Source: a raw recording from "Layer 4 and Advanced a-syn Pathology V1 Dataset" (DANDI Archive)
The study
Alpha-synuclein preformed fibrils, which seed Lewy-like aggregates, were injected into mouse primary visual cortex (V1), and neuronal calcium was imaged there in vivo months later. The layer 4 part uses Scnn1a-Cre:GCaMP8s mice, 3-6 months after injection.

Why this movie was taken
It is one of many runs collected to follow V1 activity; this is a spontaneous run, with no stimulus stated, in live mouse 1238, 5 months after injection. The file does not say whether this mouse got fibrils or was a control. Two-photon imaging of GCaMP8s, targeted mainly to layer 4 excitatory neurons; it brightens when they fire and does not label aggregates. Left: fluorescence, fixed contrast. Right: same field, dF/F against each pixel's 30th percentile in this clip, black 0% to white +59%; fine speckle is noise and embossed edges are tissue motion. The clip is raw frames 1423-2022 of 3000, recorded at 10 Hz, four averaged per frame (0.4 s), 0 to 59.6 s. Frames were downsized, rigidly aligned (largest shift 1 px) and smoothed; bleaching was not corrected. Scale is not recorded; the picture may be rotated or mirrored.

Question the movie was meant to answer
Which cells, if any, change in fluorescence without a stated stimulus, when, for how long, and do any change together?

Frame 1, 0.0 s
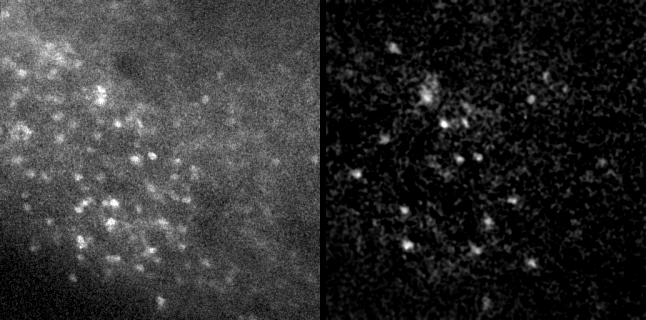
This is a patch of primary visual cortex in a live mouse, where mainly layer 4 excitatory neurons carry GCaMP8s. In V1 generally, these cells receive thalamic visual input and pass it to other cortical layers, while recurrent connections and brain state keep them active even without a stimulus. Spikes open voltage-gated calcium channels, calcium binds the sensor, and the soma brightens quickly, then dims over hundreds of milliseconds or longer as calcium is cleared. The run asks which neurons do this spontaneously, and whether any do so together. Aggregates are invisible here, and the animal's fibril status is unknown.

The network is already active: a dozen or so scattered, soma-sized spots stand above their own baselines, including a strong one near the centre of the labelled population and a broader patch above it, probably a cell or cluster with surrounding neuropil. Most labelled neurons are near baseline. Several brightly fluorescent somata show little dF/F, so their brightness more likely reflects sensor level, resting calcium or focus than a current transient. The elevated cells share this moment, but one frame cannot separate a common onset from overlapping decays of earlier events, and uncorrected bleaching could slightly inflate early values.

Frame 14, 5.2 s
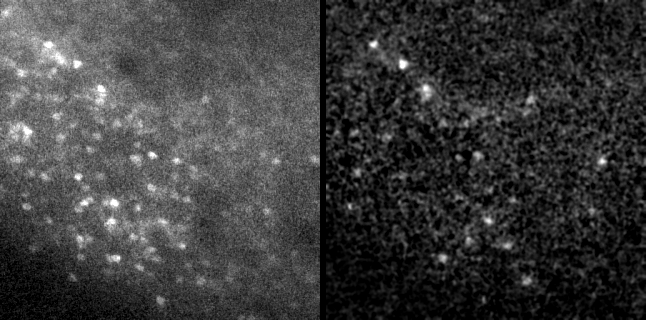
The active set turns over cell by cell, so this looks like staggered firing rather than one population burst. The strong central neuron falls by about 40% between 1.2 and 1.6 s but then holds a plateau until about 3.2 s, so calcium clearance is being offset by further spikes. The cell beside it is at least as strong from 1.6 s and stays near its peak until 3.2 s. Somata near the edges of the labelled group stay elevated to about 4-5 s, and one in the lower cluster is still up at 5.2 s. GCaMP8s decays faster than that, so these cells are probably still spiking.

New activity arises elsewhere: an isolated neuron well away from the main group is bright at 3.6-4.8 s and then dims. Along the upper edge of the labelled group, one soma already weakly up strengthens between 4.0 and 4.8 s and another joins by 5.2 s, beside the patch active from the start. That is a hint of local co-activity, from shared input or chance. The whole field also flickers frame to frame, which cannot be read as synchronous firing.

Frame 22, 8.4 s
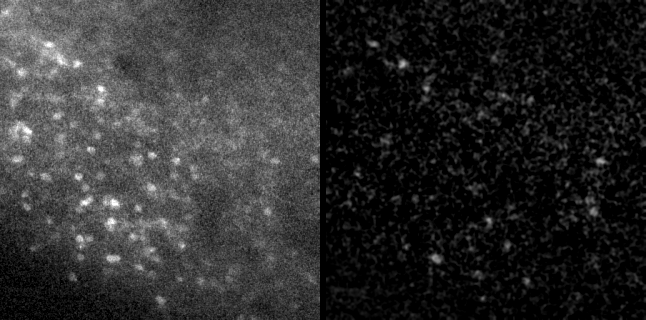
The cells along the upper edge of the labelled group separate, so their shared activity at 5.2 s does not end as a single event. The patch and the outermost soma weaken by 6.4 s, while the soma between them stays near its peak until about 7.6 s and is still clearly up at 8.4 s, more than 4 s after it strengthened. Repeated spiking probably keeps its calcium up, even if some input was shared at the start.

In the lower cluster, two neurons peak together at 5.6 s; one falls by 6.4 s, but the other is still strong at 7.2 s, suggesting renewed or continued firing. Lower still, one soma declines by 7.6 s as its immediate neighbour builds to a peak at 8.0-8.4 s, a handover that could be chance.

Away from the main group, the isolated cell rises again around 7.2 s while a nearby neuron builds from 6.4 to 8.0 s. The overlap is suggestive, but their time courses differ. At 8.4 s the background drops too, so this is not evidence of network silencing.

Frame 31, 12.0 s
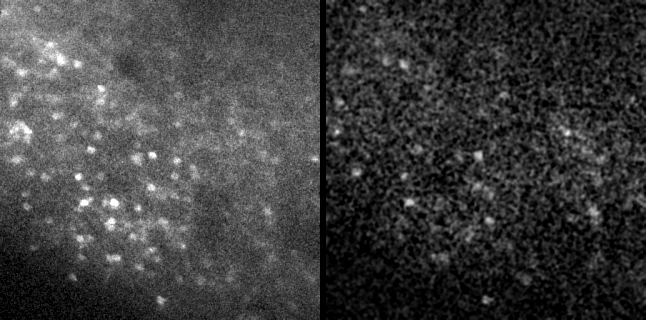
Several neurons in the lower cluster are active together at 9.6 s, the clearest overlap there so far, but they neither start nor stop as one. Three sites, a soma, a small patch beside it and a cell lower down, are already weakly up by 8.8 s, whereas the brightest soma rises only between 8.8 and 9.6 s. These cells exceed the brighter background, so real co-activity is likely, perhaps from shared recurrent or thalamic input. The lowest cell fades by 10.4 s; the brightest dims by 10.8 s and recovers by 12.0 s, probably through renewed spiking.

Activity then overlaps elsewhere. A neuron on the upper edge peaks at about 10.4-10.8 s and is nearly at baseline by 12.0 s. A central neuron rises sharply by 10.8 s and stays up through 12.0 s, suggesting sustained firing. Away from the main group, another soma appears at 12.0 s with a diffuse streak, possibly active neuropil, though the background is also raised.

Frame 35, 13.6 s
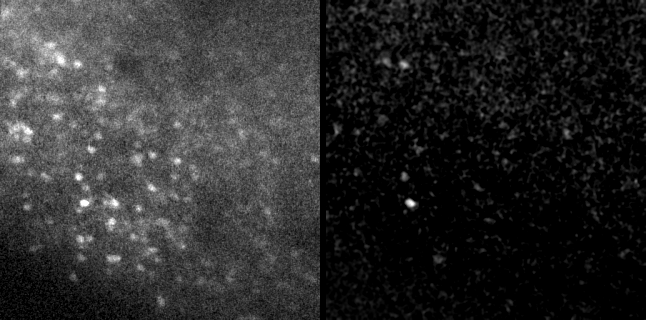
One neuron in the lower cluster becomes the dominant active cell. Already modestly up, it climbs from 12.0 to 13.2 s and holds near its peak at 13.6 s, well beyond the decay expected from a brief burst with GCaMP8s, so it is probably still firing. The soma just above it rises more weakly, is clearest around 12.8 s and is faint by 13.6 s. The next soma above, up by 12.0 s, holds a low plateau through 13.6 s. Their overlap suggests shared drive, but the different durations point to separate spike trains.

Other cells take part only briefly. The central neuron weakens at 12.4 s but is not lost until about 13.2 s, ending an event of some 2 s. Two somata further along the cluster are up at 12.4 s, one fading by 12.8 s and the other after 13.2 s, while a lower pair or patch is up at 12.4-12.8 s. A cell in the far-side bright group peaks at 12.8 s, and a distant neuron is up at 12.0-12.4 s. Two upper-edge cells stay weakly elevated. The field-wide drop at 13.2-13.6 s exaggerates the quiet, so it does not establish network silencing.

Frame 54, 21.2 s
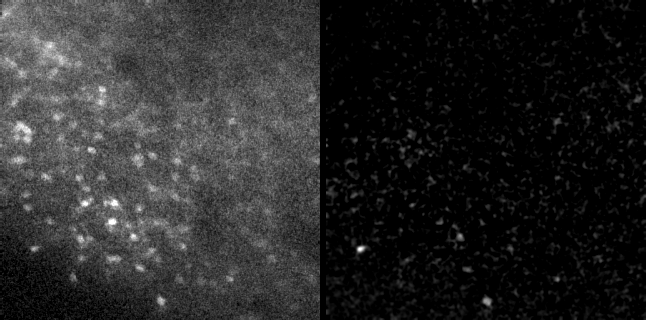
Activity passes from the dominant lower-cluster neuron to a scattered set of cells, the broadest co-activity since the opening seconds. The dominant neuron stays near its peak until about 15.2 s, then declines gradually through 16.0 s to a faint signal by 17.6 s, so it probably fired for about 4 s. Two neurons away from the main group are both up at 14.8 s, the first already bright at 14.0 s, and both weaker by 16.0 s.

Two widely separated cells on the lower border then start together. One has a brief rise at 16.4 s that clears by 17.2 s; both begin to climb in the same 0.4 s step at 17.6 s and jump sharply by 18.8 s. An upper soma, a cell at the cluster edge and two others also step up at 17.6 s, beyond their local background, and another distant neuron and a lower-cluster cell join by 18.8 s. The border pair peaks at 19.2-19.6 s, with fluorescence roughly doubled or more, and is already falling by 20.0 s and well down by 21.2 s. This near-common onset and similar decline make a shared input or network state likely, with joining times still spread over about a second.

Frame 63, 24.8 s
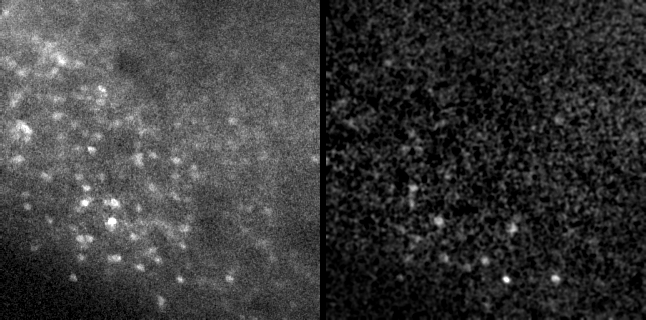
Activity moves on through the lower cluster in overlapping single-cell events. The border pair finishes clearing its calcium at different rates: one cell is near baseline by 22.0 s, while the other holds a weak tail until about 23.2 s, perhaps from a few late spikes. A lower-cluster neuron already faintly up at 21.2 s becomes very strong by 22.0-22.4 s, then fades over the next 1-2 s. A second one nearby climbs over the same steps, peaks at 22.8 s and falls by 23.6 s. A cell higher in the cluster rises sharply between 22.8 and 23.2 s and declines more gradually, still weakly up at 24.8 s, so its firing probably tapered.

A new group then overlaps. Two lower-border neurons, a cell above them and one of the cluster's two brightest somata are all up at 24.0-24.8 s. One border neuron climbs steeply from 23.6 to 24.0 s, while the other lags to 24.4 s, so shared drive is possible but their spike trains probably differ. The diffuse rise, seen first away from the main group and field-wide by 24.8 s, could be neuropil activity, but focus or brightness drift would look similar.

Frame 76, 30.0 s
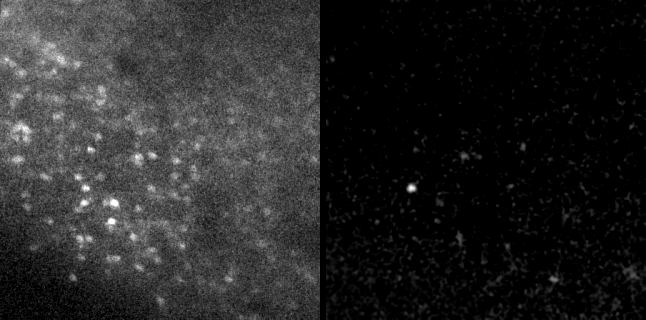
The lower cluster and its border reach a new peak of overlapping activity, then hand over to a smaller group. At 26.4 s the two lower-border neurons, the cell above them, one of the cluster's two brightest somata and a soma higher in the cluster are all strong together, joined by a neuron further up that rises between 25.2 and 26.0 s. Their onsets span about 2 s, so a shared input or brain state probably raises their firing without locking it.

They then drop out separately. The cell above the border pair weakens by 26.8 s, while the pair stays strong to about 27.2 s, fades by 28.4 s and is faint at 29.2 s. The neuron further up lasts until about 28.0 s. The bright soma declines as its equally bright neighbour rises by 28.4 s, and a central pair appears, one cell strengthening by 29.2 s.

The higher soma outlasts them all, still strong at 30.0 s after over 4 s. It sags at 29.2 s and recovers fully by 29.6 s, which points to renewed spiking rather than slow clearance. The abrupt field-wide drop at 30.0 s exaggerates the others' silence.

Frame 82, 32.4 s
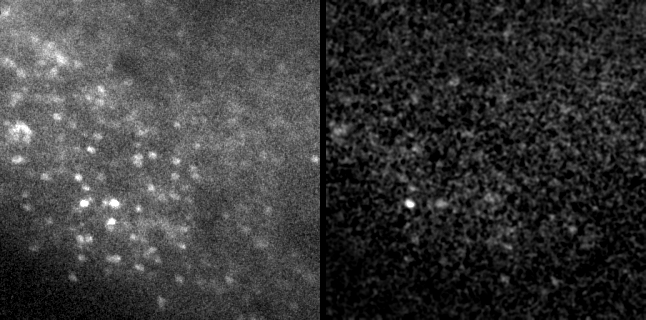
Firing seems to pass between two adjacent neurons in the lower cluster. The higher soma's long event ends: its signal falls steeply from 30.0 to 30.4 s while the background stays low, so this drop is probably real calcium clearance after spiking stopped or slowed sharply. It is only weakly elevated by 30.8 s. The neuron just below it then rises abruptly between 30.8 and 31.2 s and stays near the top of the scale through 32.4 s, which implies continued spiking. The order could reflect local circuit interaction or independent drive; one handover cannot tell.

A distant lower-border neuron rises in the same 0.4 s step, but is fading by 31.6-32.0 s and nearly lost in the background by 32.4 s. Their common onset hints at shared input, with separate spike trains setting the durations. The bright soma that rose at about 28.4 s is weakly up again at 32.0-32.4 s. The diffuse rise from 30.8 s is field-wide and does not show broad recruitment.

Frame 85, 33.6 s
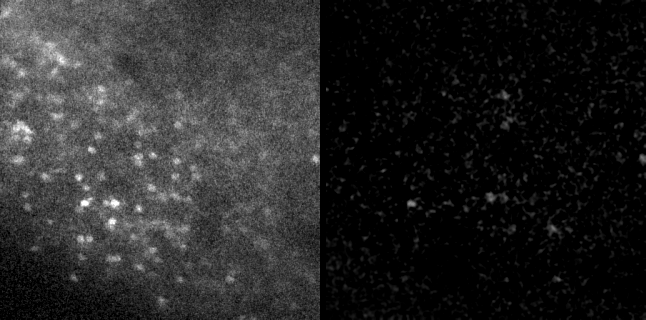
The lower-cluster neuron that took over at 31.2 s winds down its event, and no single cell replaces it. Measured against its surroundings it declines steadily from 32.0 s, is still clear at 33.2 s and about half its peak at 33.6 s. That gradual fall over 1.5 s fits spiking that tapers after about 1-2 s of sustained firing, rather than one abrupt stop; the field-wide drop in the last frame makes it look sharper. The bright soma weakly up at 32.4 s is near baseline by 33.6 s, so its firing was brief.

Weaker activity appears on the side of the cluster facing the sparsely labelled tissue. A faint patch there at 32.4 s is diffuse at 32.8 s and more compact at 33.2 s, perhaps neuropil plus a soma. Beyond the upper edge, one cell peaks at 33.2 s with a fainter one below it. Both sites remain faintly visible against the darker background at 33.6 s, but these weak, brief overlaps are poor evidence for coordinated firing.

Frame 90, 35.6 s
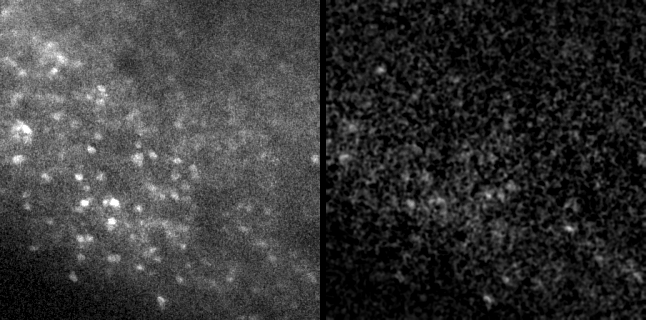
The network passes through its quietest stretch so far, with no neuron sustaining a strong event, and then activity starts again at scattered sites. The lower-cluster neuron that ended its long event leaves no strong successor. A few somata stay faintly up at 33.6-34.0 s while the background is low, so they probably hold residual calcium or fire weakly, but the low background also hides other weak activity.

One central soma stands out at 34.8 s, weaker at 35.2 s and hard to separate from background by 35.6 s, which fits a short burst followed by clearance. The large bright cell group at the far side of the labelled population rises by 35.2 s. By 35.6 s a soma near it and one well above it are up, as are a lower-border neuron and a cell in the sparsely labelled tissue, both faint at 35.2 s. Such distant, staggered onsets suggest independent firing or a loosely shared state change; the field-wide rise from 34.4 s cannot establish the latter.

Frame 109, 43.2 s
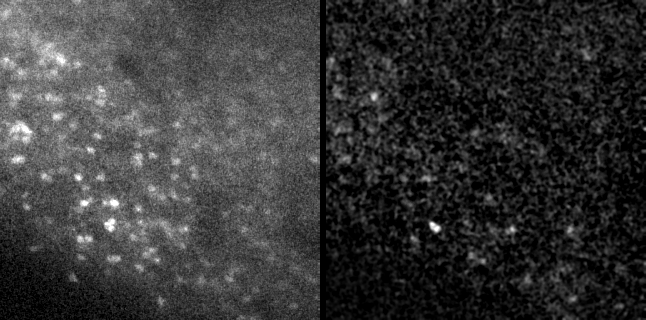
The network recovers from its quiet stretch through small, successive groups of active neurons. Two adjacent neurons on the side of the cluster facing the sparsely labelled tissue, faint at 35.6 s, are strong at 36.8 s and weaker by 38.0 s. One leads by about 0.4 s and the other lasts slightly longer, so common input is plausible with separate spike trains. At the far side, the soma below the large bright cell group builds from 36.8 s and the group joins by 38.0 s. A distant upper-edge neuron, faint at 38.0 s, jumps to its peak at 38.4 s while both are still up, then declines slowly and is last to fade, after 40.0 s.

By 42.0 s, three lower-cluster somata are elevated despite a low background, so their calcium rise is probably real. The lowest has been up since about 40 s, which argues against a single synchronous start, and all three are weaker by 43.2 s. A neuron touching a persistently bright soma rises abruptly between 42.4 and 42.8 s and stays strong at 43.2 s, probably firing a strong burst. One cell in the sparse tissue reappears from 40.8 to 43.2 s, clearest at 42.8 s, probably firing intermittently or weakly.

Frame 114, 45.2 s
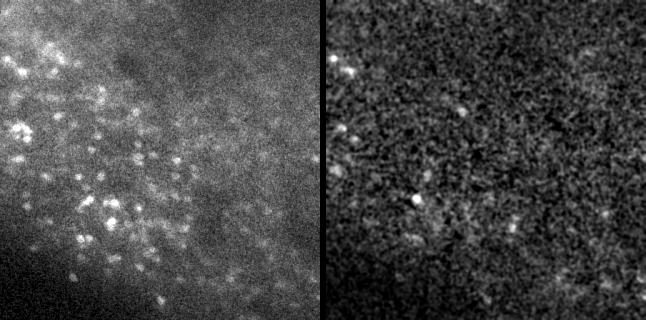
Activity passes from one fading lower-cluster neuron to a scattered new group that starts almost at once. The neuron touching the persistently bright soma is already dimmer at 43.6 s but still clear at 44.0 s, then only faint at 44.8 s and lost in the background by 45.2 s. This slow, uneven fall fits a strong burst followed by tapering spikes more than simple calcium clearance. The lowest of the earlier three lower-cluster somata strengthens again to 44.8 s, so its firing is renewed.

The far-side bright cell group builds from 44.0 s and resolves into two neighbouring active spots by 45.2 s, while a distant neuron nearer the sparse tissue strengthens gradually over the same period. Then, between 44.8 and 45.2 s, about eight scattered sites step up together: another lower-cluster neuron, two at the upper far side, one below them, and others at the cluster edge and in the sparse tissue. That exceeds what independently timed onsets produce (six or fewer in 95% of time-shuffled versions), so shared drive or a state change is likely. The whole field also peaks at 45.2 s, but these signals rise above their own surroundings and most sites do not change.

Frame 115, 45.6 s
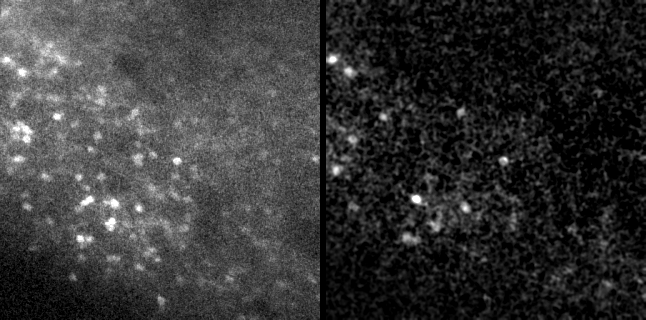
More neurons join the active set while most of those that rose by 45.2 s are still up, making this a broad, scattered co-activation. Three somata with little or no clear signal at 45.2 s stand out at 45.6 s: one at the cluster edge facing the sparse tissue, one beside the lower cluster and one among the upper far-side cells. Each rises within a single 0.4 s step as the background falls, so field-wide brightening cannot explain it; new spiking probably does. A lower-cluster pair or patch also strengthens.

The abruptly activated lower-cluster neuron stays near the top of the scale, and the two upper far-side neurons remain strong, probably still firing. In the far-side bright group, one spot is largely lost while its neighbour persists, so even adjacent sites separate. A cell between the lower cluster and the sparse tissue also fades, though the darker background exaggerates this. The near-common rise of distant cells supports loosely shared input or brain state, but recruitment is partial and staggered.

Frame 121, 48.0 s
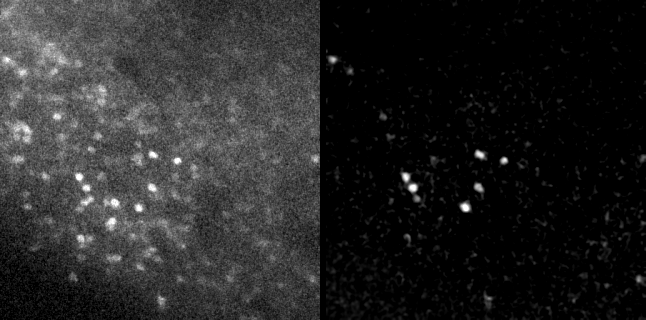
The active set condenses from a scattered population into a compact lower- and mid-cluster group, most of it recruited within about 1 s. The neuron that dominated at 45.6 s dims through 46.8 s and is faint by 48.0 s, while a close neighbour rises abruptly between 46.4 and 46.8 s and stays strong. The cell lying between them lights up only between 47.2 and 47.6 s, so activity does not simply spread from cell to adjacent cell.

Toward the sparse tissue, one neuron builds from 46.8 s and another rises sharply by 47.6 s, in the same step as the cell between the two lower-cluster neurons. These four newcomers join two cells that first stood out at 45.6 s, both still up after more than 2 s, probably through continued spiking. Meanwhile most far-side cells fade, the upper pair slowest. The group stands out at 48.0 s despite a very low background, so its co-activity is real; shared recurrent or thalamic drive is plausible, and the onsets, in two steps about 0.8 s apart after an earlier pair, argue against a single synchronous burst.

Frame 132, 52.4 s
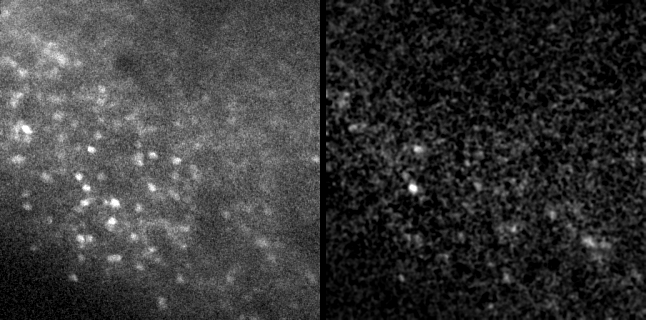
The compact group comes apart, and firing concentrates in a smaller set of cells. The four neurons toward the sparse tissue dim over about 2 s: the outer two are faint by 50.4 s, while the inner two linger until about 51.6 s, so their overlapping firing probably tapers at different rates.

In the lower cluster, the middle cell of the adjacent trio and its upper neighbour dip at 49.6 s. Both strengthen again by 50.4 s, just as a previously quiet neuron above them rises abruptly. This near-coincident rise suggests a brief shared input, but their paths then diverge. The neighbour fades, the newcomer declines gradually through 52.4 s, and the middle cell stays strong, probably firing repeatedly for over 4 s.

A cell in the far-side bright group rises by 50.8 s and weakens by 51.6 s. In the sparse tissue, a diffuse patch emerges from 50.4 s and is clearest at 52.4 s, beyond the raised background; it is probably active neuropil or slightly out-of-focus somata.

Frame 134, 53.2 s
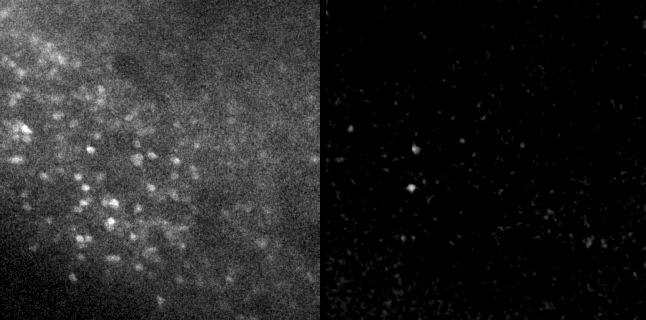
Two lower-cluster neurons keep firing while the rest of the population shows little that stands out. The middle cell of the adjacent trio is strong at 52.8 s and still clear at 53.2 s, stretching its event to more than 5 s, far longer than GCaMP8s decay, so spiking has probably been renewed repeatedly. The neuron above it stops declining and holds roughly level at 52.8 s as the background falls, suggesting that a few added spikes offset calcium clearance. Both look dimmer at 53.2 s, but the field-wide drop accounts for at least part of that. One strengthens at 52.8 s while the other only holds, so this overlap gives little evidence of shared drive.

One far-side bright-group cell remains weakly up. The patch in the sparse tissue drops sharply by 52.8 s, leaving two faint spots at 53.2 s, perhaps small active somata within neuropil. The darkening again hides weak activity, so it does not show network silencing.

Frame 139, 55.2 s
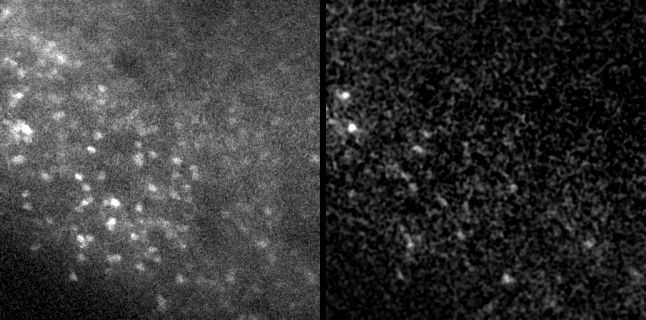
Firing shifts from the two lower-cluster neurons to a pair of neurons at the far side of the labelled population. The middle cell of the trio is still clear at 54.0 s, weaker by 54.4 s and faint at 54.8-55.2 s even though the background has risen. Its event of 6 s or more is therefore ending, probably as spiking tapers and calcium is cleared. The neuron above it stays weakly elevated, so their parallel course does not end in a shared stop.

One cell in the far-side bright group and a soma above it, both at most faintly up before, rise sharply together between 54.4 and 54.8 s. Both remain strong at 55.2 s, and the bright-group cell strengthens further, so both are probably still firing. Their matched onset suggests common input, though coincidence remains possible. A lower-border neuron, faint at 54.8 s, is clear by 55.2 s. In the sparse tissue, one of the two faint spots persists, which favours a small active soma there.

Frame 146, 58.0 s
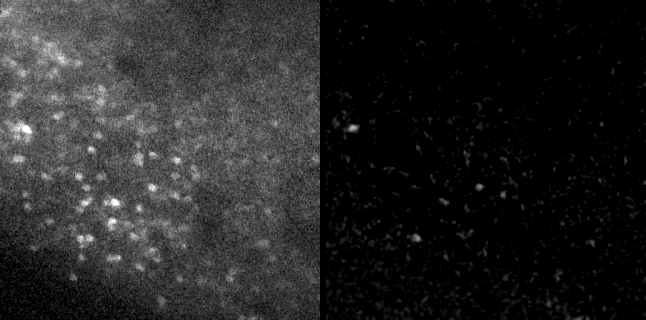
The far-side pair, which rose together, comes apart because one neuron keeps firing longer. The bright-group cell stays near the top of the scale through 57.6 s and is still visible at 58.0 s, more than 3 s after onset, so its spiking was probably sustained. The soma above it weakens by 55.6 s, partly recovers by 56.8 s and is nearly gone by 57.6 s. Any common input therefore set their start but not their duration.

The lower-border neuron dips and then peaks at 56.0 s, probably with renewed spikes, and is faint by 57.6 s. A lower-cluster soma brightens at 56.0 s and is one of an adjacent pair weakly up at 56.8-57.2 s. Another soma nearby persists to 58.0 s, as does a neuron toward the sparse tissue that has been faintly up since 56.8 s. These few cells stand out despite an abrupt field-wide drop, so their raised calcium is probably real, but the drop hides weaker activity.

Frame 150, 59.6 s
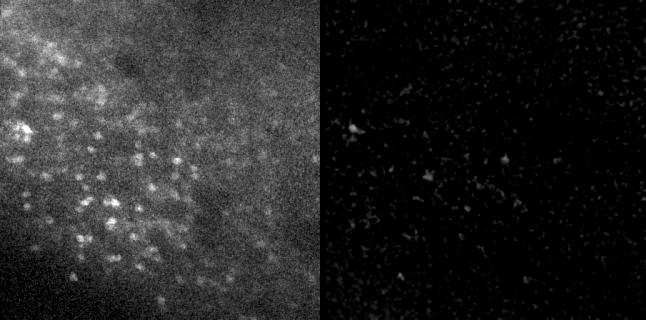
The clip ends in a low-activity phase in which one neuron persists while others take part weakly and briefly. The far-side bright-group cell, up since about 54.8 s, dips at 58.4 s but is clear again at 59.2-59.6 s despite the low background. That is nearly 5 s of raised calcium, so spiking was probably renewed. The three lower-cluster neurons active at 58.0 s are faint or lost by 58.4-58.8 s, and another soma there peaks at 58.8 s and fades over 0.8 s, fitting a short burst followed by calcium clearance.

A neuron toward the sparse tissue stays weakly up from 58.4 s, while a mid-cluster soma emerges at 59.6 s. A diffuse patch at the cluster's lower side, clearest at 58.8-59.2 s, may be neuropil. The field-wide rise and fall is not a network event. Over the minute, neurons overlap in loose, changing groups, without a clear population-wide burst.

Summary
Layer 4 excitatory neurons in mouse V1 fire without a stated stimulus. Spikes let calcium in, GCaMP8s brightens, and the signal falls as calcium is cleared. In V1 generally, thalamic input, recurrent connections and brain state shape such firing; the movie cannot separate them. Running alone is a weak candidate in the dark, where layer 4 excitatory neurons were largely unresponsive to it [PMC5030095]; lighting and behaviour are unknown here.

The active set changed throughout. A dozen or more scattered cells were up at 0 s, some for many seconds. A lower-cluster neuron dominated from about 12.4 to 16 s. Several distant cells stepped up at 17.6 s, led by two border neurons that peaked at 19.2-19.6 s. Lower-cluster overlap peaked around 26.4 s. Two adjacent neurons fired in sequence at 30.0-31.2 s. After a quiet stretch near 33.6-35.2 s, activity restarted at scattered sites. About eight sites stepped up together at 45.2 s, and a compact group stood out at 48.0 s. One of its cells stayed active until about 54 s. A far-side pair rose together at 54.8 s, and one was still up at 59.6 s.

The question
Largely answered. About 90 soma-sized sites changed. Brief events under 1 s were the most common, many lasted 1-3 s, and about 25-30 sites stayed up for 4 s or more. The long events ending near 30 and 54 s belong to the same neuron. Some cells did change together: onsets coincided more than time-shuffled versions of the same traces predict, most clearly at 45.2 s (eight sites; six or fewer in 95% of shuffles). Other candidates are 17.6-18.8, 26.0 and 47.6 s. Only a minority joined each time, durations differed, and there was no population-wide burst. Field-wide flicker hides weak events. Fibril effects cannot be judged.

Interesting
1. Many neurons stay bright for 4 s or more, some with dips and full recoveries. Repeated firing is likely; slow calcium clearance or strong buffering is possible. I am fairly confident of the durations, less so of the cause. Cell-attached recording during imaging would separate these, and comparing fibril and control mice would test for a disease link.

2. Distant cells sometimes start together but stop separately, as after 45.2 s. Shared input may trigger firing while each cell's excitability or other inputs set its duration. Confidence is moderate for coincidence beyond chance, low for the cause. Repeating the shuffle over all 3000 frames, with pupil and running recorded, would test brain state.

3. Adjacent neurons sometimes seem to take turns, as at 30.0-31.2 s, but this looks like chance: across the minute that pair was no more opposed than time-shifted traces, and nearby cells were no more alike than distant ones. Direct links may be sparse: about 6% of tested mouse layer 4 pairs were connected in slices [PMC6158007]. Stimulating single cells with holographic optogenetics would show whether one influences another.

